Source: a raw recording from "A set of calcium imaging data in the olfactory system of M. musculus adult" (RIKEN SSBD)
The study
In vivo two-photon GCaMP imaging of sensory neurons, their axon terminals in olfactory bulb glomeruli, and mitral/tufted cells, comparing activity during nasal airflow and during odors at several dilutions.

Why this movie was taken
It is one trial of a series with benzaldehyde/ethyl hexanoate mixtures under periodic or continuous airflow. Here the mixture is 'BZehx' 1:10000 (name and dilution read from the file label; proportions unknown) with continuous airflow in place of sniff pulses (inferred); the odor itself may be pulsed. The signal is from mitral/tufted cells, inferred to be dendrites in glomeruli; GCaMP variant not recorded. Both panels show the same 509 x 24 µm strip, 0.66 µm per displayed pixel. Top, gray: fluorescence. Bottom: dF/F against the 41-46 s mean; black no change, red +30%, yellow +80%, white +150% or more, blue -25%, cyan -50%. 188 frames, 0.106 s apart, each the mean of 3 scans, cover 41.0-60.8 s of a 315 s recording. Odor onset, first of six presentations, is inferred at about 48 s, not recorded. Smoothing and averaging limit fine detail; detector offset, motion and bleaching are uncorrected.

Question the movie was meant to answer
Does fluorescence change along the strip around the inferred odor time under continuous airflow, and if so where, when and in which direction?

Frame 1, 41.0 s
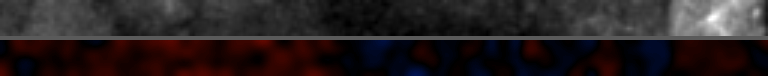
Mitral and tufted cells, the output neurons of the olfactory bulb, are being recorded before the odor is thought to arrive. Each typically sends one apical dendrite into a single glomerulus, where its tuft receives glutamate from axons of sensory neurons sharing one odorant receptor. Periglomerular and short-axon cells shape that input by inhibition, so an odor can excite some glomeruli's output cells and suppress others. GCaMP reports the resulting calcium, which enters with spikes and synaptic depolarization and lags them.

Sniffing normally delivers odor in pulses and also drives mechanosensitive sensory neurons. Continuous airflow should remove most of that rhythm, so this trial asks how the output cells respond to a benzaldehyde/ethyl hexanoate mixture without it.

For now the cells appear to be near rest. One end of the strip holds a sharply bounded, bright structure, probably a densely labelled glomerular tuft; its brightness may reflect more indicator or higher resting calcium, not necessarily activity. The darker middle is probably sparsely labelled or between glomeruli. The dF/F map shows a weak, broad rise across the opposite half and small patchy dips elsewhere, all well below 30%. These could be spontaneous activity, but noise, motion or early bleaching would look similar, especially where fluorescence is dim.

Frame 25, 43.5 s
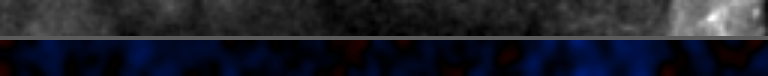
The output cells are still in their pre-odor state, with resting fluorescence fluctuating weakly and no sustained response. The broad rise at 41.0 s was gone by 41.4 s and did not persist. That is too quick for slow bleaching, so my earlier mention of early bleaching now looks unlikely.

The fluctuations are sometimes organized by tissue domain. Around 42.3 s the dim region beside the bright tuft and a separate patch in the opposite half both dipped, while tissue between and around them was level or slightly raised. By 42.7 s both had risen, still below about 30%, and then fell back. Each patch spans roughly 50-75 µm, about glomerular size, and the one beside the tuft stops at its edge. Sister cells sharing a glomerulus are known to have correlated activity, so this may be spontaneous firing, though small movements could mimic it. The bright tuft itself barely changed, so its brightness probably reflects indicator or steady calcium.

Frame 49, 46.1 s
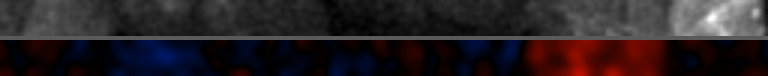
The output dendrites next to the bright tuft are now active together, in the clearest calcium rise so far. This domain was below baseline at about 43.2-44.3 s and wavered around it until 45.8 s. It then jumped to about 15% on average within roughly 0.1 s at 45.9 s, peaked at 46.0 s and is already easing at 46.1 s. So abrupt a step suggests a brief synchronous burst, probably in sister cells sharing a glomerulus. The domain spans about 90 µm, wider than I estimated earlier, and stops sharply at the tuft, whose cells stay near baseline. The tuft's unchanged outline and texture make motion a weaker explanation.

Around 44.8-44.9 s, the far end and a separate patch in that half also rose, but were back near or below baseline by 45.2 s, so those look like fluctuations.

The current rise precedes the inferred odor time by about 2 s. It may be spontaneous or airflow-driven, or the odor may have arrived earlier than inferred; whether it lasts should help.

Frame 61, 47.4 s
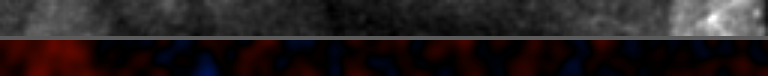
The output dendrites beside the tuft did not hold their calcium rise. It had more than halved by 46.2 s and was gone by 46.4 s. The domain was slightly below baseline at 46.5-46.6 s, rose briefly to about 8% at 46.8 s and is near zero at 47.4 s. This makes early odor arrival unlikely and supports a brief synchronous burst in sister cells, although a fall within about 0.2-0.3 s would require a fast GCaMP variant. The tuft keeps the same texture as well as the same outline throughout, so a focus shift is a poor explanation.

At the opposite end, the moderately bright domain, perhaps another glomerulus, was weakly raised by about 5% at 46.3-46.7 s, near baseline by 46.8 s and up again by 7-9% at 47.4 s, close to the size of its resting fluctuations. Its timing differs from that of the domain beside the tuft, so the two probably fluctuate independently. With no sustained response yet, the cells still appear to be in their pre-odor state.

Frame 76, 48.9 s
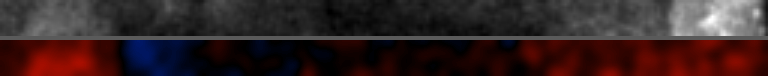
The output cells are probably starting to respond to the odor, with dendrites in several glomerular domains changing together about 0.9 s after its inferred onset. By 48.9 s calcium is up by about 15% at the far end and 12% in the bright tuft, both from near baseline about 0.1 s earlier, and by about 8% in the domain beside the tuft. This is the tuft's first clear rise, so its cells can be driven despite their quiet baseline.

The region bordering the far-end domain instead falls below baseline, weakly from 48.6 s and to about -5% on average at 48.9 s. Neighbouring excitation and suppression would fit interneurons inhibiting output cells with weaker input, but the dip is still only about twice this region's resting variation.

The domain beside the tuft dipped almost throughout at 47.9-48.0 s and recovered by 48.2 s, probably another pre-odor fluctuation. The opposite signs and near-baseline middle argue against a uniform brightness change, and steady outlines argue against tissue movement. The joint rise has barely begun, so persistence will be the test.

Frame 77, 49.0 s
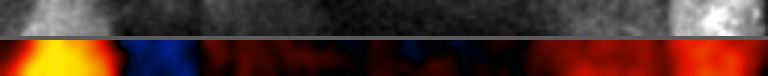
The output cells are now clearly responding, most likely to the odor, and the drive differs between glomeruli. In about 0.1 s, calcium in the far-end domain climbs from about 15% to 65-75% on average across some 55-60 µm, and above 80% in places, while the bright tuft rises more modestly from 12% to about 32%. A jump this fast and uniform suggests that sister cells fire a synchronous burst as sensory input arrives. Glutamate spillover and gap junctions are known to synchronize such cells within a glomerulus. The far-end glomerulus probably has the receptor better matched to the mixture.

The domain beside the tuft lags, reaching about 16%, and the middle stays near baseline. The region bordering the far-end domain remains below baseline, now more evenly over about 45 µm with sharp edges. This strengthens the case for suppression of one glomerulus's output cells, perhaps by interneurons, although mixture components can also antagonize each other at the receptors (PMC7335155) and the signal there is dim. Stable outlines and the size of the rises make movement an unlikely main cause.

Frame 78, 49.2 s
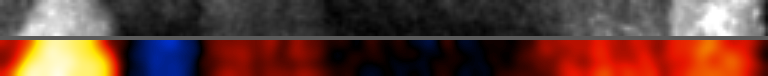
The odor response is strengthening and recruiting more output cells, but by different amounts in each glomerulus. In about 0.1 s, calcium in the far-end glomerulus climbs from about 73% to nearly 120% across its core, locally up to 140%, with its fluorescence visibly brighter. Its sister cells are probably still firing, with GCaMP summing calcium from successive spikes.

The domain beside the tuft, which lagged at 49.0 s, now rises to about 25%, while the tuft itself reaches nearly 40%. Weaker sensory input takes longer to bring cells to threshold, which could explain this domain's delay. Its rise is patchy, so its dendrites are perhaps driven unequally.

The suppressed region deepens slightly within the same boundaries, to about -15% at its center. The domain on its middle side is now recruited too, rising from 6% to about 15% over some 75-80 µm. With excited domains on both sides, the dip looks confined to one glomerulus. This favors local inhibition by periglomerular or short-axon cells, although loss of excitatory drive could look the same.

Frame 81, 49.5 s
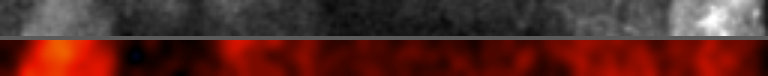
The first strong burst is ending in the early glomeruli, with their excitation and their neighbour's suppression fading together. Calcium in the far-end glomerulus stays near its peak at 49.3 s, then falls to about 60-70% at 49.4 s and 30-35% at 49.5 s. The tuft roughly halves over the same time, while the domain beside it peaks at 49.3 s, at about 33%, before falling. Spiking has probably dropped sharply, letting calcium be cleared.

The suppressed glomerulus stays low until 49.3 s, partly recovers by 49.4 s and is near baseline at 49.5 s. Its release as its excited neighbour quiets fits inhibition recruited by that neighbour's input, though timing alone cannot prove the link. The domain on its other side reached about 20% at 49.3 s and still holds 15%, so it outlasts the early burst. The dim middle beyond it rises late and evenly to about 9%, perhaps from weak, slow drive.

Feedback inhibition, or a pause in sensory input from odor pulsing or residual breathing, could end the burst. So large a fall in about 0.2 s suggests fairly fast GCaMP kinetics, making the brief pre-odor burst at 46.0 s more plausible.

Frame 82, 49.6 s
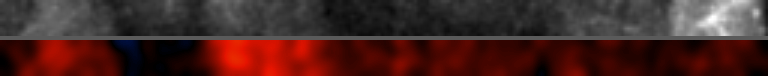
The output cells' activity now stands highest in a glomerulus that outlasts the early ones. The domain on the middle side of the suppressed glomerulus, recruited from 49.2 s and at about 20% by 49.3 s, makes a second rise from 15% to about 25%, locally above 30%, across roughly 75 µm. Meanwhile, the far-end glomerulus drops to about 15%, and the tuft and the domain beside it fall to about 7%. This domain's cells therefore took part in the first burst but keep firing later, because of weaker or slower sensory input, or because inhibition from the early burst has lifted. Opposite changes across the strip argue against a uniform brightness change, and the tuft has regained its resting texture, so a focus shift is a poor explanation. The dim middle stays raised at about 9%.

The suppressed glomerulus pauses at baseline, with only a faint dip in a narrow part nearest the far end, although its excited neighbour is quieter. That dip is too small to separate from noise; if real, the newly active domain could also recruit inhibition.

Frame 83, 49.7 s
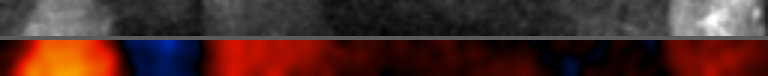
The far-end glomerulus is firing a second burst about 0.6 s after the first began to climb steeply: calcium in its output cells jumps from about 15% to about 45-50% within roughly 0.1 s. The tuft also rises modestly, to about 15%, while the domain beside it stays near baseline with small dips, much as it lagged in the first burst. Repeated bursts could come from odor pulses, residual breathing or rhythmic feedback inhibition within the bulb; one repeat cannot separate these.

The suppressed glomerulus drops again across nearly its full width as its neighbour fires, from baseline to about -7%. This supports the link between the two, although shared timing still does not show which cells inhibit it. The later domain on its other side falls only slightly, so its activity now overlaps the new burst.

Outlines and texture in the tuft hold still through the lull and the rebound, so movement is unlikely to have produced either.

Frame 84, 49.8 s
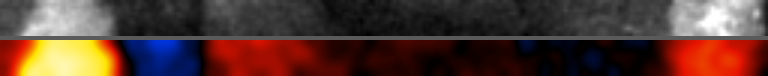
The far-end glomerulus is now in a full second burst: calcium in its output cells roughly doubles in about 0.1 s, from 45-50% to about 100-110%, approaching the first peak. The glomerulus itself is visibly brighter while its outline stays in place, so the rebound is real firing rather than movement. The cells are probably being re-excited by fresh sensory input or by release from feedback inhibition. The tuft's cells join in, reaching about 31%.

The suppressed glomerulus stays low across its width and deepens slightly, to about -10%, again tracking its excited neighbour. That repetition strengthens the case for shared timing, though reduced excitation still remains possible.

The later domain on its other side gains nothing and eases to about 18%, so its cells follow a different time course rather than this burst. The domain beside the tuft is still near baseline with small dips. It also lagged at first before, so it may yet be recruited.

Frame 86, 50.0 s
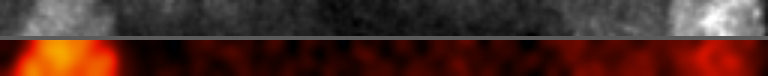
The second burst is ending much as the first did, with excitation and suppression fading together. Calcium at the core of the far-end glomerulus eases from about 110% to 90% at 49.9 s and about 50% by 50.0 s, as spiking probably drops and calcium is cleared. The tuft holds about 31% at 49.9 s before declining to 19%. The suppressed glomerulus starts recovering at 49.9 s and is slightly above baseline at 50.0 s, so the pairing with its neighbour has now repeated at both onset and release.

The domain beside the tuft is recruited late again, but only to about 11%, no larger than its spontaneous rises, so this part may not be odor-driven. The later domain on the middle side loses most of its calcium, starting while the far-end glomerulus is still near its peak, which supports its separate time course. The dim middle stays raised at about 6%.

The two peaks lie about 0.6 s apart. Other trials of this strip, with continuous and with periodic airflow, show two far-end peaks at the same spacing and within about 0.1 s of these times. Free-running breathing should not align so well, so odor delivery or the bulb's own circuits are likelier pacemakers.

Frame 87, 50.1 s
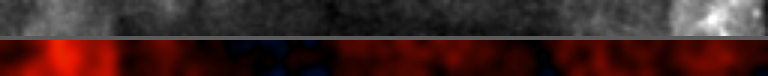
The far-end glomerulus keeps quieting after its second burst: calcium in its output cells roughly halves again in about 0.1 s, to around 25% at the core and less toward its outer edge. The decline closely matches that after the first burst, so firing has probably nearly stopped, with the remaining signal reflecting calcium clearance and GCaMP decay. The tuft eases to about 10%, while the domain beside it holds a weak rise of about 7%.

The suppressed glomerulus now overshoots, to about 7% above baseline, roughly three times its resting variation. That fits inhibition lifting as its neighbour quiets, perhaps with mild rebound firing, if it lasts. The later domain on its middle side has lost its response, with patches just below baseline, so its cells did not hold their activity through this lull as they did at 49.6 s. The dim middle beyond it stays slightly raised.

If the rhythm continues, a third burst should begin near 50.3-50.4 s.

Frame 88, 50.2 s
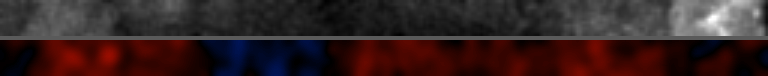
The output cells are still in the lull after the second burst, but suppression has now moved to a different glomerulus. The later domain, near 25% about 0.6 s ago at 49.6 s, falls to about -4% across most of its 75-80 µm, from only scattered dips at 50.1 s. Its cells have reversed sign at a similar phase of the rhythm. Delayed inhibition, or a pause after their own firing, could cause this, although the signal is dim and needs to persist. Outlines stay still and neighbouring domains move in opposite directions, so movement is a poor explanation.

The far-end glomerulus keeps clearing calcium, down to about 10%, while the tuft returns to roughly baseline. The domain beside the tuft keeps its weak rise, outlasting the tuft. The previously suppressed glomerulus stays about 7% above baseline across its width, so its overshoot is lasting, and the dim middle also holds about 7%. No third burst has started yet.

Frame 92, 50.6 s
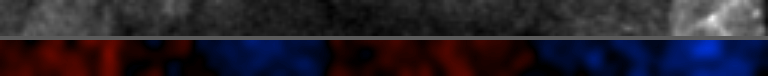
The expected third burst has not come by 50.6 s, and excitation has given way to suppression in the tuft. A steady rhythm now looks less likely; the end of an odor pulse, or adaptation, could explain the gap. The far-end glomerulus stays weakly raised at about 8%, without a jump.

The tuft crosses below baseline at 50.3 s and deepens to about -11% on average, locally -20%, by 50.6 s. The domain beside it loses its late rise and slips to about -4% from 50.5 s, no more than its usual resting dips. The tuft's undershoot would fit inhibition outlasting the bursts, or loss of tonic drive, and suggests that part of the tuft's brightness was resting activity. It is deepest in the central dendrites that were most excited by the bursts, as expected of a change in the cells rather than of movement.

The later domain remains suppressed and more evenly so, at about -6%, strengthening that reading. The previously suppressed glomerulus held its overshoot until 50.4 s and is now near baseline, while the dim middle stays about 5% up, so suppression has changed places rather than spread everywhere.

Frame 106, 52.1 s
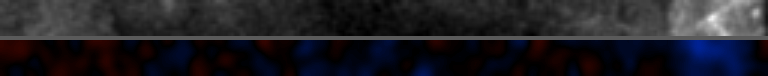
The output cells are mostly returning to rest after the two bursts, but the tuft stays suppressed. Its calcium has been below baseline since 50.3 s, was lowest at about -12% near 50.8-51.0 s and has eased to about -7% by 52.1 s. That is too long for a brief focus shift, though slow focus drift remains possible. The cause is probably lingering inhibition or reduced tonic firing.

The domain beside the tuft shares this suppression little if at all. It stays slightly low, by 2-6%, until 51.1 s, turns positive from 51.2 s, reaches about 9% at 51.8 s and is back at baseline by 52.1 s, perhaps a pre-odor-like fluctuation.

The later domain's weak suppression lasts through about 51.9 s, then breaks up. The dim middle keeps its small rise until 51.2 s and then returns to baseline, a slower, weaker odor-linked signal than in the early glomeruli. The far-end glomerulus stays raised by about 8-10% until 51.4 s, then fluctuates around baseline without a third burst. The odor drive has therefore probably ended or adapted, with recovery times differing between glomeruli.

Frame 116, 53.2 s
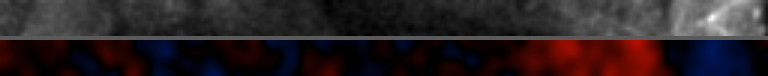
The output dendrites beside the tuft fire a brief burst of their own, most likely spontaneous rather than a third odor burst, because the far-end glomerulus does not join in. Calcium in this domain first rises patchily to about 8% at 52.5 s, is back near baseline by 52.6 s and dips below it across the domain at 53.0 s. It then jumps to about 13% on average by 53.2 s across some 95 µm, locally above 20%, with fluorescence visibly brighter. This repeats the pre-odor rise of 46.0 s in extent and nearly in size, supporting synchronized firing of sister cells.

The tuft's suppression fades to near baseline by 52.8-52.9 s, then partly returns, to about -6% at 53.1 s. This makes steady slow focus drift unlikely. The returning dip is deepest before its neighbour jumps, so inhibition from that neighbour's burst is a poor explanation; it may be the tail of the tuft's own slow recovery.

The far-end glomerulus stays weakly raised, then is near baseline, and the middle only fluctuates.

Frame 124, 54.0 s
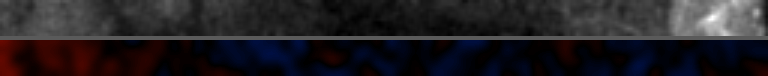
The output dendrites beside the tuft end their burst quickly and then undershoot. Their calcium peaks at about 14% at 53.3 s, halves by 53.4 s, is near baseline at 53.6 s, sits about 4% below it at 53.7-53.9 s and is back near baseline by 54.0 s. A slight undershoot also followed the pre-odor rise of 46.0 s, so these cells may pause after firing together, through feedback inhibition or their own membrane currents. External tufted cells are known to fire spontaneous bursts (PMC8664379) and could pace such events.

The tuft is only 1-3% below baseline throughout, with no further dip tied to its neighbour's peak. This gives no support to inhibition between them.

The far-end glomerulus is weakly raised by about 5%, with faint positivity extending into the formerly suppressed one. Without a jump, this looks like weak drive or spontaneous activity, not a third odor burst. The later domain dips again, most clearly at 53.4-53.5 s, but only weakly and intermittently.

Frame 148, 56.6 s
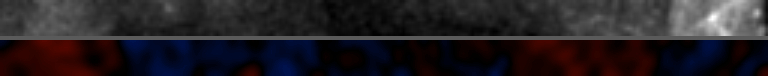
The output cells are back to spontaneous-like activity, with glomeruli fluctuating largely on their own schedules and no return of the odor bursts. The dendrites beside the tuft rise together again at 55.3 s, to about 9% on average across their domain, then fall to about -8% at 55.9-56.0 s and are up by about 5% at 56.6 s. This repeats the rise-then-undershoot pattern, supporting a pause after joint firing, though the irregular spacing argues against a steady pacemaker. The tuft stays near baseline or slightly below.

The far-end glomerulus is up by 7-8% at 54.4-54.6 s, near baseline at 54.9 s, up by about 9% at 55.7 s, below baseline at 56.1 s and up again at 56.6 s. These small swings favour intermittent firing over steady weak drive.

The formerly suppressed glomerulus sits 2-4% below baseline through most of 55.6-56.6 s whether its neighbour is up or down, so their link is not apparent outside the odor response. The later domain dips too, to about -7% at 55.7-55.8 s.

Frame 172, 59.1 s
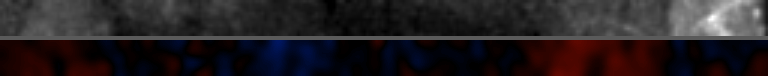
The output cells remain in spontaneous-like activity, with no third odor burst. The dendrites beside the tuft fall from a weak rise to about -8% across some 90 µm by 57.0 s and stay mostly low until 58.2 s. They then fire another burst of their own, about 10% on average at 58.4-58.6 s with sharp edges at the tuft, which is over by 58.7 s, and are rising again at 59.1 s, to about 7%. The dip at 57.0 s follows only a modest rise, so a pause after joint firing is not the only reading: these cells may fire at a low tonic rate, and the dip may mark moments when they fall silent together. The tuft takes no part.

The far-end glomerulus falls to about -5% at 57.4 s, rises to 6-7% at 57.6 and 57.9 s and is near baseline during the 58.5 s burst. The two domains show no consistent relation, so any shared drive is at most intermittent.

The formerly suppressed glomerulus stays a few percent below baseline through most of this time, with its neighbour low at 58.3 s and slightly raised at 58.7 s, and is near baseline at 59.1 s. This further weakens their link outside the odor response.

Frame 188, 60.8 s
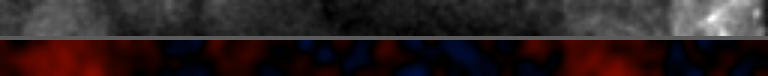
The output cells end the recording in spontaneous-like activity, with no third odor burst. The dendrites beside the tuft lose their rise by 59.4 s, stay below baseline through 60.3 s, burst again to about 13% at 60.6-60.7 s and are already easing at 60.8 s. A low phase of nearly a second fits a pause after joint firing, or a lapse in tonic firing. The far-end glomerulus swings separately: it is slightly below baseline at 60.0 s, up by 9% at 60.3 s while the other domain is low, and at about 11% at 60.8 s. The formerly suppressed glomerulus is then near baseline, so this neighbour's weak activity does not reliably suppress it.

These swings set the scale for the odor response. The far-end bursts of about 110-120% at the core are some ten times larger. The rise beside the tuft at 49.3 s, about 33%, is twice its largest spontaneous event, so it too is probably odor-driven, but its second, 11% rise is not distinguishable. One presentation cannot settle the cause; the later five could.

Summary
Mitral and tufted cells carry odor information out of the bulb. Sister cells sharing a glomerulus receive the same receptor-specific input, which local interneurons shape. Before the odor (41.0-48 s), the inferred glomerular domains fluctuated weakly, mostly on separate schedules; the domain beside the tuft fired brief joint bursts of up to 16%. From 48.9 s the far-end glomerulus burst to nearly 120% at its core by 49.2 s, fell by 49.5 s, then burst again to about 110% at 49.8 s. The bright tuft joined both bursts at 30-40%. The domain beside it followed late, to 33% in the first burst and weakly in the second. The far-end glomerulus's neighbour was suppressed during both bursts, released between them, and overshot by about 7% afterwards. The domain beyond that neighbour was active from 49.2 s, peaked near 49.6 s, then was weakly suppressed from 50.2 to about 51.9 s. The dim middle rose late by 4-9%, from 49.4 to 51.2 s. The tuft fell below baseline at 50.3 s, to about -12%, largely recovering by 53 s. Thereafter the domains returned to weak fluctuations, with no third burst by 60.8 s. Strong excitation was therefore brief, and recovery differed between glomeruli.

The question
Yes for where, when and in which direction; partly for cause. Fluorescence clearly changes from about 48.9 s, 0.9 s after the inferred onset, and in both directions. The far-end glomerulus and tuft rise (49.0, 49.2, 49.8 s), the far-end glomerulus's neighbour falls (49.0, 49.8 s), the next domain rises then falls (49.2-49.6, 50.2 s), and the middle rises slightly and late (49.5-51.2 s). The tuft is later suppressed (50.6, 52.1 s). The far-end bursts are some ten times its swings before and after. The rise beside the tuft at 49.3 s is twice that domain's largest spontaneous event. A second continuous-airflow trial of the same strip shows the same main pattern within about 0.1 s, which links it to the stimulus, although odor time is inferred. This trial also lacks the 0.6 s rhythm that air pulses drive in a periodic-airflow trial, which supports the continuous-airflow label.

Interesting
1. The far-end glomerulus fired two bursts with peaks about 0.6 s apart, despite presumed continuous airflow. The same spacing and nearly the same times recur in another continuous-airflow trial and a periodic one, so free-running breathing is an unlikely pacemaker; odor pulses or bulb feedback remain. The tuft's outline and resting texture held still between bursts, so movement is an unlikely cause. Record odor concentration at the nose, and image sensory terminals for the same two peaks.

2. Suppression of the neighbour tracked both far-end bursts but not that glomerulus's weaker activity at other times, perhaps because lateral inhibition needs strong input. In other work strong lateral inhibition came from only about 5% of surrounding glomeruli (PMC6367436). Under periodic airflow this region follows the air pulses and stays low during the odor, so reduced sensory drive, including antagonism between odorants at the receptors (PMC7335155), would look alike. The suppression is fairly certain, its mechanism is not. Image sensory terminals there, and stimulate the far-end glomerulus alone with and without GABA receptor block.

3. The tuft's excitation gave way to suppression lasting over two seconds, deepest in the dendrites that had been most excited, possibly lingering inhibition or lost tonic firing. Timing is fairly clear, mechanism uncertain; an undershoot also follows in both other trials, which makes focus drift unlikely. Check all six presentations with motion correction and a calcium-insensitive marker, then record spikes.

